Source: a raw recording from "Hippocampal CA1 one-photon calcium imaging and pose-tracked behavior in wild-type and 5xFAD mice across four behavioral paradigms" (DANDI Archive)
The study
A collection of 201 sessions from 47 mice in open fields (plain, patterned floor, with objects) and a contextual fear task, made for asking how CA1 cells represent place, movement, objects and context across days, genotypes and treatments.

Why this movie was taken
One recording of many, not chosen for what it shows. Wild-type male H03, 7 months, freely explores a round 98 cm arena with a plain floor, first of two sessions; no drug or stimulus is listed. Dorsal CA1 is imaged through a GRIN lens; GCaMP6s brightens as calcium rises. Left: fluorescence, fixed contrast. Right: local rise above each pixel's 30th percentile, diffuse background subtracted, black 0 to white +17.8%; field-wide changes show only on the left. The clip lasts 59.43 s from 383 s into the session: 178 frames, about 0.34 s apart, each averaging 10 raw frames, so fast changes are blurred. Pixels 2.53 µm. Rigid motion correction; lossy compression leaves blocky texture. The behaviour camera is not shown. Scored rearing: 1.2-2.3, 5.4-6.2, 16.7-17.5, 19.4-20.4, 42.4-43.0, 55.5-56.3 s. Longest centre visits: 6.4-14.6 and 22.0-31.0 s. Two-second mean speed: 2-22 cm/s.

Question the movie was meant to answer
Which spots in the field change brightness, when, and does any change coincide with running, rearing or position in the arena?

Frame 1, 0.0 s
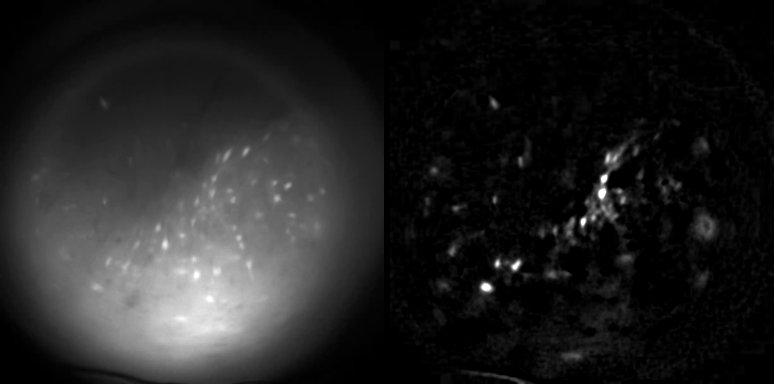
Dorsal CA1 is at work in a freely exploring mouse, with a sparse subset of its neurons holding raised calcium. Most of the soma-sized spots are probably pyramidal cells, which take input from CA3 and entorhinal cortex and send CA1's output onward. In other work, many of these cells fire in bursts when the animal crosses a particular place, modulated by speed, heading and theta rhythm. Each burst opens voltage-gated calcium channels, and GCaMP6s reports the calcium entry with a rise over a few hundred milliseconds and a decay of about a second or longer, so a bright cell may have fired shortly before this frame.

The labelled cells lie mostly along an oblique band and in scattered groups beside it. Only a few stand well above their own low baseline: two neighbours within the band, one further along it, and three toward its lower end. Many cells that look bright in raw fluorescence are near baseline, so their brightness reflects indicator level, focus or resting calcium rather than current firing. Fainter haze and streaks along the band could be neurites or out-of-focus cells.

The mouse is not scored as rearing yet; the first rear comes at 1.2 s. The recording asks whether cells' transients follow running, rearing or position, which one frame cannot show.

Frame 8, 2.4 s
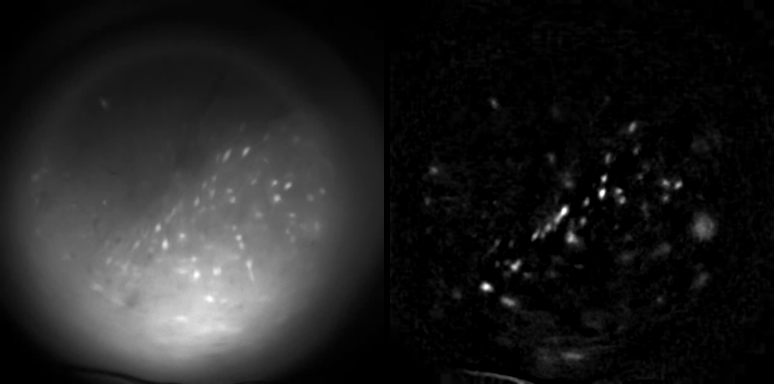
Activity is passing from one small set of CA1 cells to another while earlier calcium clears. A cluster just below the bright pair in the band brightens by 0.3 s and peaks around 0.7 s, then dims, and the fine haze around the pair is nearly gone by 1.3 s. That haze was probably neurites or out-of-focus cells whose calcium has decayed. The pair and the brightest cell at the band's lower end dim more slowly, as expected if GCaMP6s is clearing after strong bursts or if they are still firing.

New signals follow: a soma-sized spot beside that lower cell is clear by 1.3 s, and an elongated row along the band's middle strengthens from 1.3 s, its upper end brightest at 2.0 s. The row could be several closely packed cells or an active cell with its process.

This row rises during the rear at 1.2–2.3 s, but one coincidence cannot separate rearing from place, and a slight focus shift as the head lifts could contribute.

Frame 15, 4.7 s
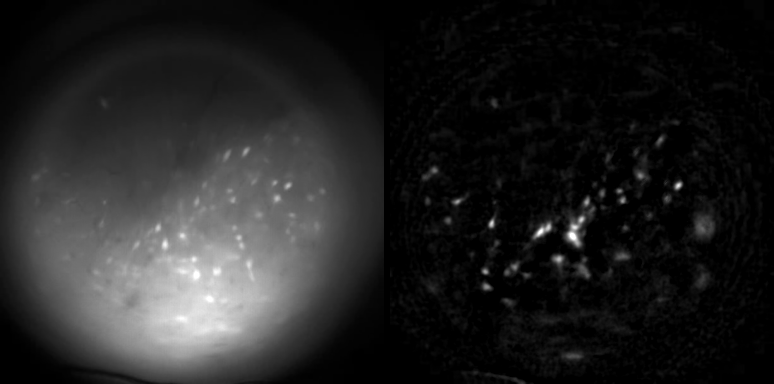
Different CA1 cells are being recruited one after another while others recover, and the mouse is in neither a scored rear nor a long centre visit. To the side of the band, a soma with a fine process becomes active abruptly between 2.4 and 2.7 s. The process fades within about a second while the soma stays bright, probably because a thin neurite clears calcium faster or holds less indicator. A second elongated source farther out appears by 4.0 s and is weakening by 4.7 s.

Within the row, the upper end decays to near baseline by 4.0 s, then the lower part brightens sharply at 4.4 s. This independence favours several cells over the single cell with a process considered earlier. The cluster beside the row peaks near 3.0 s, dips and brightens again by 4.4–4.7 s, suggesting renewed firing or a neighbour joining. The band's lower-end cell only declines.

Such staggered onsets would fit place-related firing, but position is not shown; these recruitments do not need a rear.

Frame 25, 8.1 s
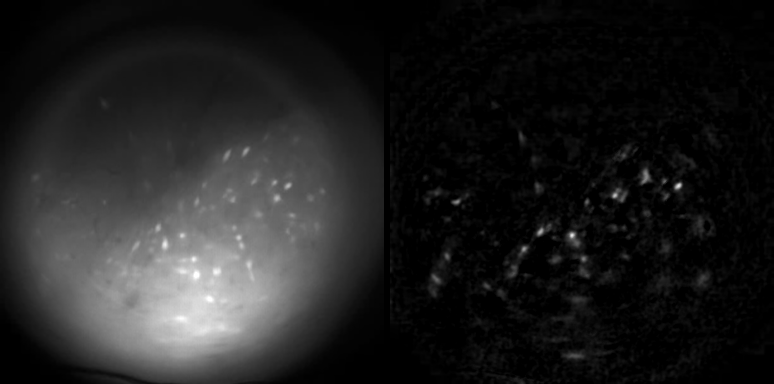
CA1 activity shifts to a different set of cells as the mouse goes from a rear (5.4–6.2 s) into a long centre visit (from 6.4 s). The two groups brightest at 4.7 s now separate. The central cluster mostly declines, its upper chain fading by about 7 s and leaving one compact spot, as expected if firing has slowed and calcium is clearing. The elongated source beside it dims to 5.7 s, then its lower end brightens by 6.4 s and stays raised past 7 s, so a cell there probably fired a fresh burst.

Farther along the band, one cell strengthens from 7.1 s, and close neighbours join by 8.1 s. The soma with the fine process has faded.

This turnover would fit place-related firing. However, the 6.4 s burst began around the end of the rear and the centre entry, so neither can be singled out. The tissue also seems to shift slightly, so the new faint streaks may be movement residue.

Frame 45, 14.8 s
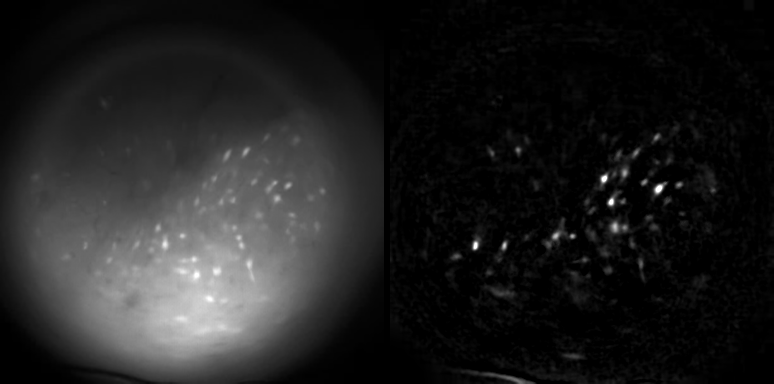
During the long centre visit (6.4–14.6 s), CA1 cells fire in two waves, one during the fastest running of this stretch (two-second means of 18–22 cm/s, 8–12 s) and one as the mouse slows. First a soma off the band's lower part brightens abruptly by 9.1–9.4 s with haze along one side, and clears by about 12 s. An upper-band soma then rises from 9.7 s into a much larger transient, with a diffuse tail. Raw fluorescence shows it peaking near 10.7–11.1 s and falling smoothly, to about a third by 14.8 s, so its steady brightness is the display ceiling rather than renewed firing. The tail fades faster, as expected of a neurite or out-of-focus neighbour. Two mid-band cells peak around 10.4–11.8 s.

The second wave starts at 12.1–12.8 s, when two upper-band cells rise almost together with one at the far lower end, and all three stay raised to 14.8 s. A neighbour of the last joins by 14.1 s.

No rear is scored, and the waves start about 3 and 6 s after entry, so entry alone cannot explain them; place or speed could. Small somata sharpen slightly, but far less than these cells brighten.

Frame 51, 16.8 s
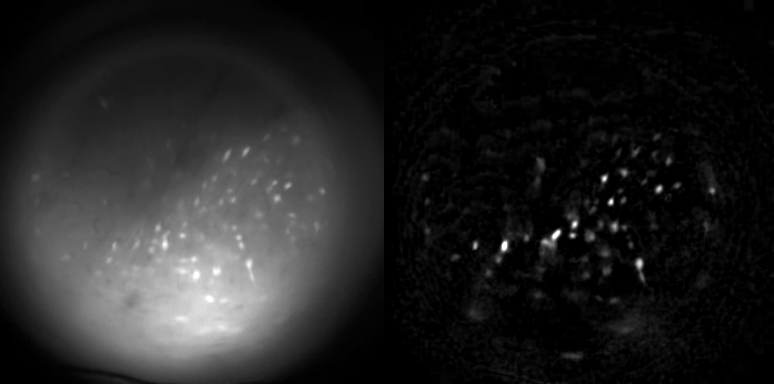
CA1 activity moves from the upper band to cells in the middle and lower band just after the mouse leaves the centre. Upper-band cells recruited during the visit, including the strongest one, gradually dim but stay raised, consistent with reduced firing and slow calcium clearance.

An elongated mid-band cell strengthens from 15.8 s and is very bright by 16.1 s, with a neighbouring source and diffuse haze, probably neurites or out-of-focus cells. Another soma with a fine process, on the opposite side of the band from the one that fired at 2.7 s, brightens more gradually along with its process, suggesting repeated firing. By 16.8 s, a lower-band cell and one just above the mid-band cell have brightened abruptly, while the outer lower-end cell dims.

The mid-band burst precedes the rear scored from 16.7 s, so the rear did not start it; preparatory movement or place could contribute. The two latest onsets coincide with rearing. Vessel edges and faint streaks sharpen from about 16.1 s, so tissue movement may account for some weak signals, but hardly for these opposite changes in nearby somata.

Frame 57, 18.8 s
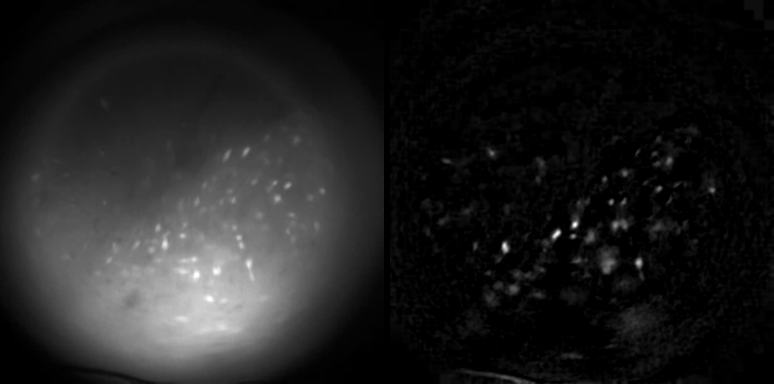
CA1 activity continues in the middle and lower band through the end of the rear (17.5 s), while most upper-band cells keep dimming as their firing presumably falls and calcium clears. One upper-band cell does the opposite: it is faint at 16.8 s, bright through the rear at 17.1–17.5 s, and nearly gone by 18.8 s, so it probably fired a short burst during the rear. The lower-band cell stays very bright to 17.8 s, then weakens, as expected if its burst ended around the rear. The soma with the process dims to about 18.1 s, its process first, and starts to recover by 18.8 s.

A diffuse patch wider than a soma appears beside the mid-band at 17.1 s, is strong by 17.5–17.8 s and still raised at 18.8 s. It probably comes from out-of-focus cells or active neurites, rather than one sharp soma.

The cell just above the mid-band cell dims by 17.8 s, then brightens again by 18.5 s, suggesting renewed firing between rears. This weakens rearing as its sole driver. Hazy spots emerging at the lower end by 18.8 s are less certain, because the field's edge shifts from 18.1 s and focus may have changed.

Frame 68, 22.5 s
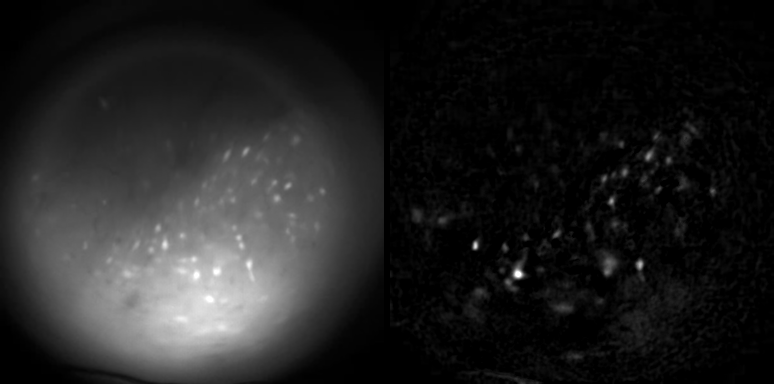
CA1 activity moves to the band's lower end as the rear (19.4–20.4 s) finishes, where one cell fires the strongest burst of this interval. The two mid-band cells dim during the rear, while the earlier lower-band cell holds its level until 20.1 s and then weakens. Its neighbour is only slightly raised at 20.1 s and strong by 20.5 s, peaking at 20.8 s with a broad streak running toward the mid-band. This is probably its dendrite, partly out of focus, although overlapping neurites could contribute. By 22.5 s the streak is at about a quarter of its peak while the soma keeps about half, fitting faster calcium clearance in a thin process.

An outer lower-end cell switches on abruptly by 21.2 s. Both onsets come with the mouse by the wall, before the centre visit (from 22.0 s), so entry did not trigger them. The first falls too close to the end of the rear to exclude a link; place could also drive them, but fast running is unlikely (about 4 cm/s). Upper-band cells rise again from 21.2 to 22.5 s, around entry, but streaks at 21.8 s suggest tissue movement, making these weaker rises less certain.

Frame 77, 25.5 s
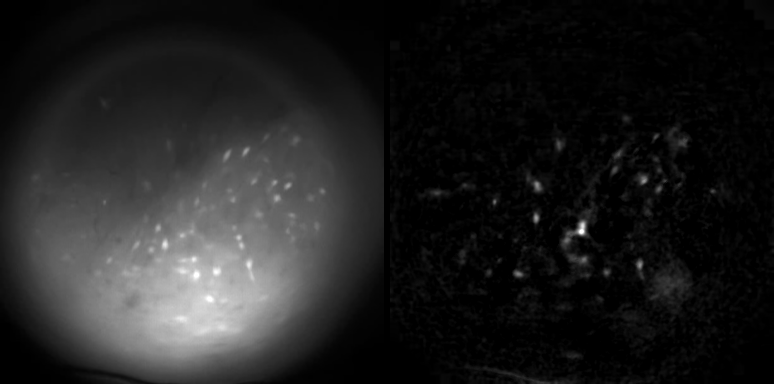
CA1 activity turns over again while the mouse stays in the centre: the lower-end cells recover as others fire off the band and then in its middle. The strongest lower-end cell and its outer neighbour dim steadily, fitting reduced firing and calcium clearance. The diffuse mid-band patch also fades after 22.8 s, while the soma with a fine process stays raised.

Off the band, an elongated source emerges by 23.5 s, and a compact soma near it is bright by 24.2 s. In the mid-band, a hazy arc appears by 24.5 s, before a soma at its upper end fires strongly between 24.8 and 25.5 s. The arc is probably neurites or out-of-focus cells; its earlier rise suggests more than this one cell contributes. A faint streak up the band could be a dendrite or movement residue.

No rear is scored, and these onsets come more than a second after entry, so neither rearing nor entry alone explains them. Many upper-band cells dim although the visit continues, so being in the centre does not by itself keep them active; exact place or speed could matter.

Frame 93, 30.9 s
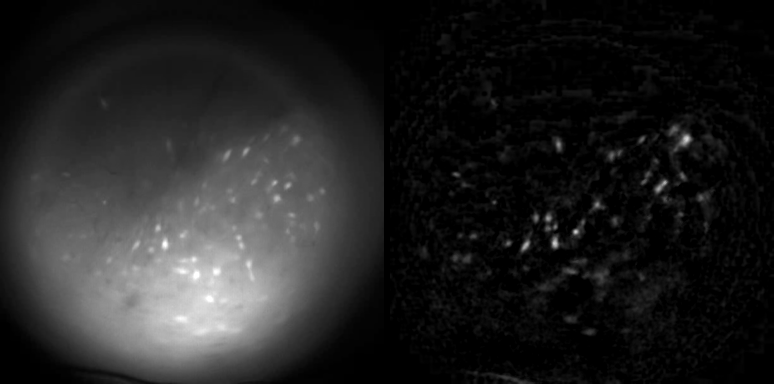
CA1 activity spreads along the band late in the centre visit, passing from a mid-band cluster to cells on either side. The mid-band burst widens into a tight three-lobed group by 26.5 s. One lobe then persists, strengthening again around 29.2 s before dimming by 30.9 s, while its neighbours and the arc fade. This separate timing indicates several adjacent cells, at least one probably firing repeatedly.

The soma with the fine process returns near baseline by 28.2 s. By then, several somata have risen beside the compact off-band cell, which was already bright at 26.5 s. An outer lower-end source also rises, peaks near 29.2 s and clears by 30.9 s. In the upper band, one cell is active to about 29 s, then an elongated neighbour rises by 29.9 s and a soma at the upper end is bright by 30.9 s.

With no rear scored and the mouse still in the centre, this turnover favours finer place, heading or speed signals. Vessels sharpen by 30.9 s, so a focus shift may explain the weakest late signals.

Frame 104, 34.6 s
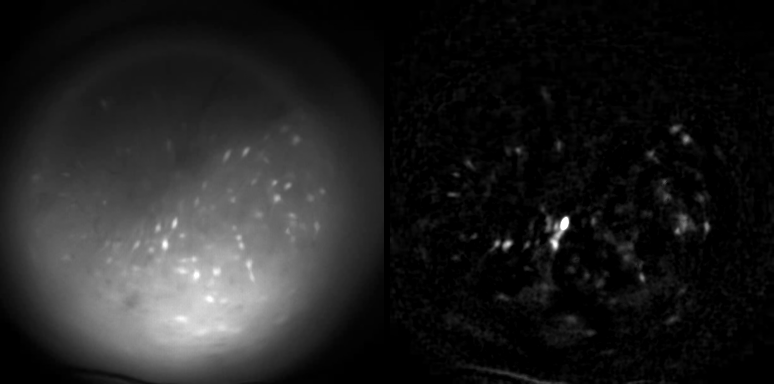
One CA1 cell in the lower band fires the strongest burst of this interval, about a second after the mouse leaves the centre (31.0 s) and while it runs fast (17 cm/s on average over 30–32 s). The soma is near baseline at 31.6 s and bright by 31.9–32.2 s. Raw fluorescence, which is not limited by the display ceiling, shows a brief shelf and then a larger second step from 32.9 s, peaking around 33.6–33.9 s and already falling slightly by 34.6 s. Two groups of spikes about a second apart would explain the two steps. A branched process lights up with it, running past an already active neighbour and away from the soma. This is probably a dendrite, where backpropagating spikes can open calcium channels, though the neighbour may own part of it. By 34.6 s it is at about half its peak while the soma keeps nine-tenths, so it clears first.

Nearby cells change separately: two small somata beside it weaken, while one farther out brightens by 31.6 s and stays raised. The elongated upper-band cell fades, but the upper-end somata remain active. A hazy arc, probably neurites or out-of-focus cells, appears by 32.9 s.

With no rear scored, place, heading or speed could drive the burst. The field's edge shifts around 33.9 s, after its onset, so movement does not explain it.

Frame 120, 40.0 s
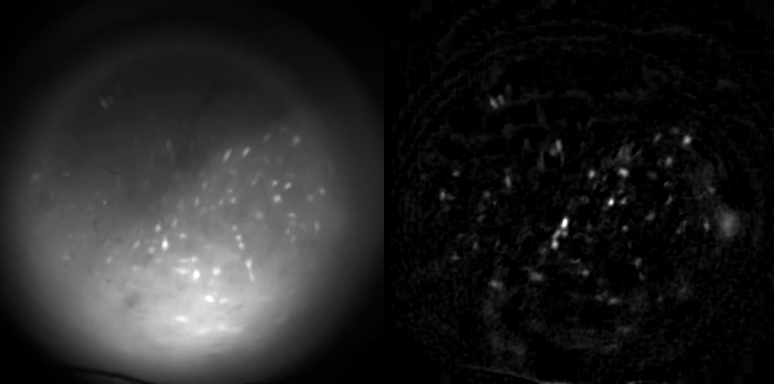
CA1 activity moves up the band while the strongest lower-band cell recovers slowly. That soma stays at the display limit through 37.3 s and is still raised at 40.0 s, almost 8 s after onset. Raw fluorescence shows that this is mostly the tail of one very large transient: it falls smoothly throughout, halving about every 3.5 s, with no second rise. Clearance after smaller bursts here is faster, so some tapering firing, or slower clearance after a large calcium load, probably stretches the tail. The neighbour it overlaps dims too, and the small lower-band somata and the hazy cluster beside the upper band fade by 38.3 s.

An elongated cell higher in the band builds from 36.3 to 37.3 s and weakens by 38.9 s, just as a cell beside it rises. A mid-band soma switches on strongly between 37.3 and 37.9 s and is dimming by 40.0 s, when another above it is active.

With no rear or long centre visit scored, this sequence could reflect place, heading or speed elsewhere in the arena. Doubled, toothed spots off the band from 38.3 s suggest tissue movement, so those signals, and the broad patch at the far side at 40.0 s, remain uncertain.

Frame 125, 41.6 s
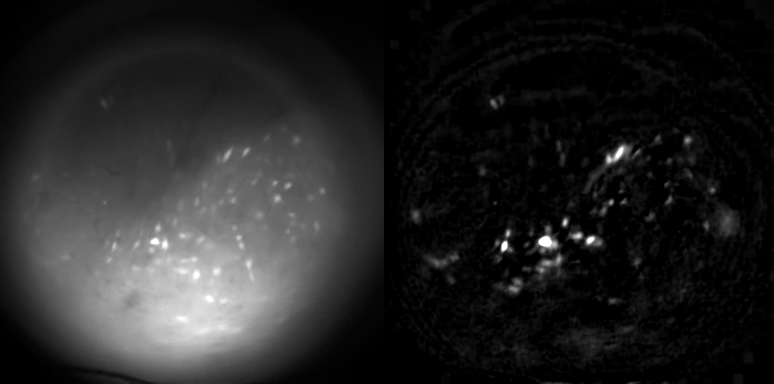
Several CA1 cells are recruited almost together across the lower band and the upper band, the largest group of strong onsets so far, while the long-active lower-band soma finally nears recovery. An outer lower-end cell switches on by 40.3 s. By 40.6 s, a cell beside the fading soma and another toward the mid-band are bright. The first of these reaches the display limit and its bright area keeps widening to 41.6 s, as expected if it is still firing and calcium is accumulating. Haze builds just below it from 41.0 s, probably from its neurites or out-of-focus neighbours.

The elongated upper-band cell rises more gradually, and a streak extends down the band, perhaps its dendrite. Meanwhile the mid-band somata active at 40.0 s dim, so this is not a uniform brightening.

The mouse is by the wall and speeds up, from a mean of 10 to 16 cm/s at about 40 s, so running or the place it crosses could recruit them together. The next rear starts at 42.4 s, so it did not start these bursts. The far-side patch persists, which favours out-of-focus cells over a brief tissue shift.

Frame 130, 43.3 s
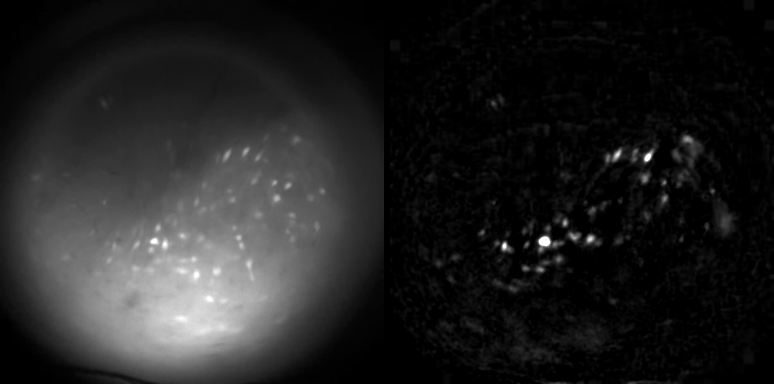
CA1 activity passes to a new cell in the upper band around the rear (42.4–43.0 s), while most cells recruited just before it begin to recover. The elongated upper-band cell dims steadily and the streak below it fades faster, which fits a dendrite clearing calcium ahead of its soma. A cell further up is faintly raised at 42.0–42.3 s, bright by 43.0 s and strongest at 43.3 s, so most of its burst probably fell within the rear, although its first rise came slightly before it was scored.

In the lower band, the strongest soma stays at the display limit, but its transient is several times that limit. Raw fluorescence around its saturated core peaks at 42.0–42.6 s and is already falling at 43.3 s, so its strongest firing has probably ended. A two-lobed source beside it peaks at 42.3 s and then dims, so its rise began before the rear. The outer lower-end cell and the haze below also weaken.

A diffuse patch grows at the band's upper end from 42.3 s, as small somata nearby brighten. The field's edge shifts at 42.3–42.6 s, so focus change could contribute to these weaker signals.

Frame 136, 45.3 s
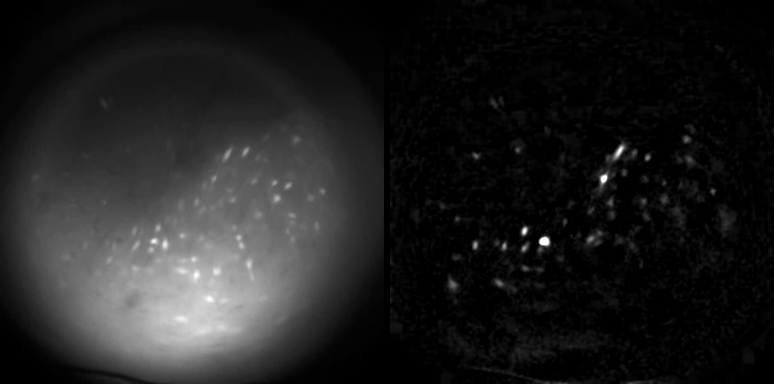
Shortly after the rear (ended 43.0 s), CA1 activity passes to a lower-band cell and then to a pair in the upper band. The lower-band cell, next to the soma still at the display limit, switches on abruptly by 43.6 s along with a streak running toward the mid-band. The streak falls to half its peak by 44.3 s and to a fifth by 45.0 s, while the soma takes until about 45.3 s to halve. This again fits a dendrite clearing calcium ahead of its soma. A lower-end source also brightens by 43.6 s, then weakens.

In the upper band, two cells rise at 44.3 s and are strong by 44.7 s. One is probably the elongated cell that was recovering at 43.3 s, now firing again, or a close neighbour. The other lies where a cell was active at the start and again from 12.4 s, so it is probably the same cell reactivated. A tail below them has weakened by 45.3 s. The cell that fired during the rear dims throughout.

A wavy off-band process, probably a neurite, appears by 43.6 s and fades by 45.0 s. With no rear or long centre visit scored, place, heading or speed could drive these onsets, and their stagger argues against one shared trigger.

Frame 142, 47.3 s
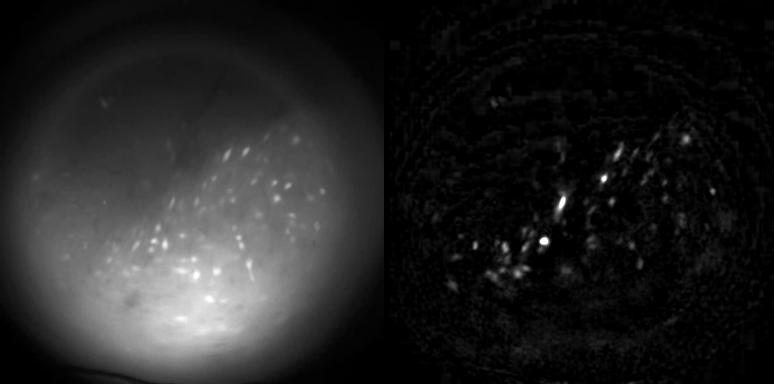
CA1 activity appears in a tight group at the band's lower end, then in a single mid-band cell, while the upper-band pair slowly recovers. Between 45.7 and 46.0 s, a lower-end soma strengthens and a hazy, several-lobed cluster lights up below it, strongest around 46.0–46.3 s and weaker by 47.3 s. One lobe lies where the strong lower-end cell fired at 20.8 s, so that cell has probably fired again; neighbouring cells and neurites contribute the rest. The field's edge shifts at 46.0 s and may inflate the haze, but the nearby lower-band cell dims at the same time, so not everything there brightened together.

The mid-band cell switches on by 47.0 s and is very bright by 47.3 s, with tapering ends that may be the bases of its processes. A faint off-band patch precedes it; its link to this cell is uncertain, as tissue movement is visible from 46.7 s.

The soma at the display limit has actually lost about half its peak raw fluorescence by 47.3 s, so its burst is over or waning and calcium is clearing. No rear is scored. The mouse makes a short centre visit (46.2–47.8 s) at about 20 cm/s, so place, heading or speed remain possible drivers, though the lower-end group began just before entry.

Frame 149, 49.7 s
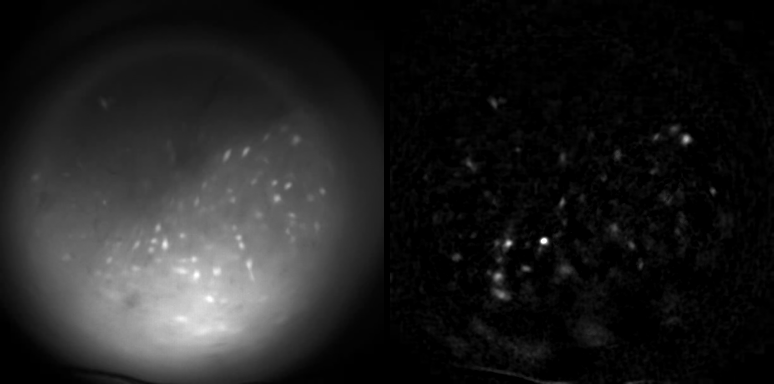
CA1 activity contracts to a few cells as the mid-band burst ends, while the band's lower end recruits new ones. The mid-band cell dims steadily from 47.7 s and is close to baseline by 49.7 s, its tapering ends fading first, as expected if it fired one short burst and GCaMP6s then cleared. The lower-band soma that switched on about 9 s earlier still looks saturated, but raw fluorescence has fallen smoothly to roughly a third or less of its peak, halving about every 3 s. Its larger transient therefore takes longer to drop below the display limit, and its slower decline leaves room for some tapering firing but shows no new burst.

The upper-band pair nears baseline, while a cell at the band's upper end stays raised. At the lower end, a hazy patch appears by 48.0 s, a soma just above it is bright by 48.3 s, and another farther up strengthens by 49.4–49.7 s. A diffuse source beside the band peaks around 48.3 s and fades.

Tissue movement sharpens many spots at 48.3 s, but the lower-end signals outlast it. With no rear or long centre visit scored, place, heading or speed could drive them.

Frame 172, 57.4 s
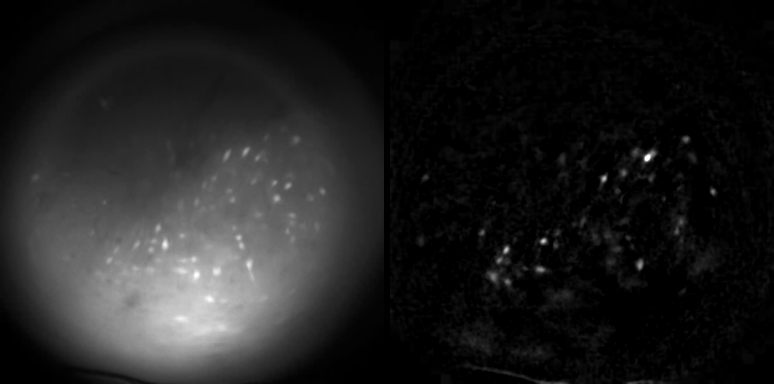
CA1 activity passes through the middle of the band to one strong upper-band burst around the rear (55.5–56.3 s), while the large lower-band transient finishes clearing. That soma drops below the display limit around 53–54 s and is only moderately raised at 57.4 s, with a slow tail that could include weak firing.

A two-lobed lower-band source and a mid-band soma are bright by 51.0 s, then fade. By 53.7 s a cell beside the recovering soma and one higher in the band are active, and the soma with the fine process has risen; it stays raised to 57.4 s. The higher one lies where a cell fired at 44.3 s, so it is probably the same cell again. Many doubled, streaky spots at 52.4–54.7 s suggest tissue movement, so the weakest are uncertain.

The upper-band burst comes from the same place as the cell that fired around the rear at 43.0 s. It is inactive at 55.1 s, rises by 55.7 s, and is very bright from 56.1 to 57.4 s, while its surrounding haze fades. A close neighbour, which fired during the rear at 17.1 s, brightens first, by 55.4 s. A link to rearing is therefore possible for this pair, but neither fired at the first two rears, and place or speed remain alternatives. Lower-end cells brighten afterwards, as the two-lobed source sharpens again.

